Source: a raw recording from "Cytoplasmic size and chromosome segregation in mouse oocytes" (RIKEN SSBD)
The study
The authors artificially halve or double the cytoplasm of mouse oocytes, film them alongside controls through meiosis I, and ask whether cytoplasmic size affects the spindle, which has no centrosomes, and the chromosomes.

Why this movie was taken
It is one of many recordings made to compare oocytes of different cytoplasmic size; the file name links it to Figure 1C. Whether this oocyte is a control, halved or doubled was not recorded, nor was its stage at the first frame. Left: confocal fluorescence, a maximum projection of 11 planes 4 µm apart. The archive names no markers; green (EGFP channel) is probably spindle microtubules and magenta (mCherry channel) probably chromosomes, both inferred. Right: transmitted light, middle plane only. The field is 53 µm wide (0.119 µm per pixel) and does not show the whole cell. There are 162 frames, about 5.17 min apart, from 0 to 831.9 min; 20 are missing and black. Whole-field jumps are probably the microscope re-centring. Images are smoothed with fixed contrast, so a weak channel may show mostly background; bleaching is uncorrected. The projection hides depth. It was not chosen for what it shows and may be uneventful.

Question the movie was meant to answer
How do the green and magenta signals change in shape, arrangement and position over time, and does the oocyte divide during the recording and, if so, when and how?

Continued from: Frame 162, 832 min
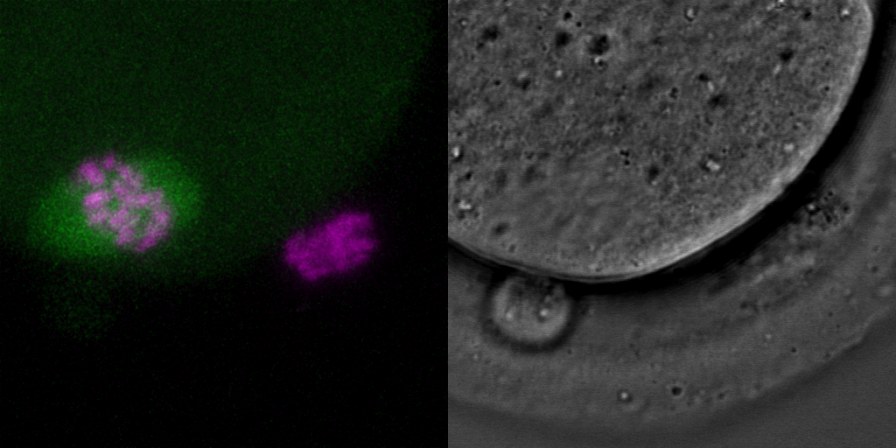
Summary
The oocyte separates homologues on a spindle it builds without centrosomes, then discards one set in a small polar body. It began in prophase I, with nucleus and nucleoli intact and one probable microtubule-organizing centre at the nuclear surface (0 min). Germinal vesicle breakdown fell between 62 and 67 min, and chromatin condensed into bivalents. Probable microtubules touched the chromatin by 78 min and enclosed it by 88–93 min, forming a ball with bivalents at its surface by 145–160 min. The ball became bipolar around 217–305 min while the bivalents moved from a belt toward a plate, which was tightest at 465–486 min. Meanwhile the chromosomes came from about 19 to 11 µm from the nearest visible cortex (140–543 min). Between 558 and 568 min the homologue sets parted abruptly, probably through APC/C and separase, and reached 28 µm apart by 589 min. The division site narrowed around a probable midbody (615 min) and lost its visible microtubule bridge by about 656 min. Without re-forming a nucleus, the oocyte built a second spindle, seen as bipolar by 816–832 min. The polar body swelled at 729–734 min and lysed at 765–775 min.

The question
The movie answers clearly that the oocyte divides once, unequally. The plate at 481 min, the separated sets at 568 min and the pinched midzone at 615 min show when and how. Anaphase began a little over eight hours after nuclear breakdown. Loss of the polar body's marker at 775 min, while the oocyte kept its own, shows that the cells were sealed apart; the moment of abscission was not resolved.

Shape and arrangement are answered partly: tilt and projection blur alignment and bivalent counts, cell rolling could mimic part of the approach to the cortex, and marker identities are inferred. No second division occurs by 832 min. The size class was not recorded; the cell's edge fits a diameter of about 72 µm, so it is probably not halved. One oocyte alone cannot test any effect of cytoplasmic size.

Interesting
1. The cortex raised two bulges at 568 min, and one became a chromosome-free sphere. A spindle lying side-on to the cortex probably let both chromosome sets induce protrusion before rotation, as described for meiosis II (PMC8448345). Another oocyte of this dataset makes the same pair of bulges and a sphere, so this is not unique to one cell. I am fairly sure of the sequence, less of its cause. At 832 min the sphere retains faint marker after the polar body lost its own, suggesting they were separate. Imaging active Ran, actin and membrane in 3D would test this.

2. The polar body swelled within one 5 min step, lost its microtubules in that same step, and burst about half an hour later while the oocyte survived. Membrane or ion-pump failure, degeneration or phototoxicity could cause this. Lysis is nearly certain, its cause unknown. Dyes for membrane integrity and caspase activity, osmolarity changes and lower-light controls would help.

3. The nuclear envelope dented at 10–21 and 36–41 min, with a distinct microtubule-marker focus at the dented side. The focus persisted from 0 min, reached into the nuclear outline at 31–41 min and broke into patches by 47–52 min. Organizing centres probably pull on the envelope through dynein while being stretched (PMC4501430). I am moderately confident that the focus is real and sits at the dent, less that it makes the dent. Labelling pericentrin and lamin, then inhibiting dynein or actin separately, would distinguish the forces.

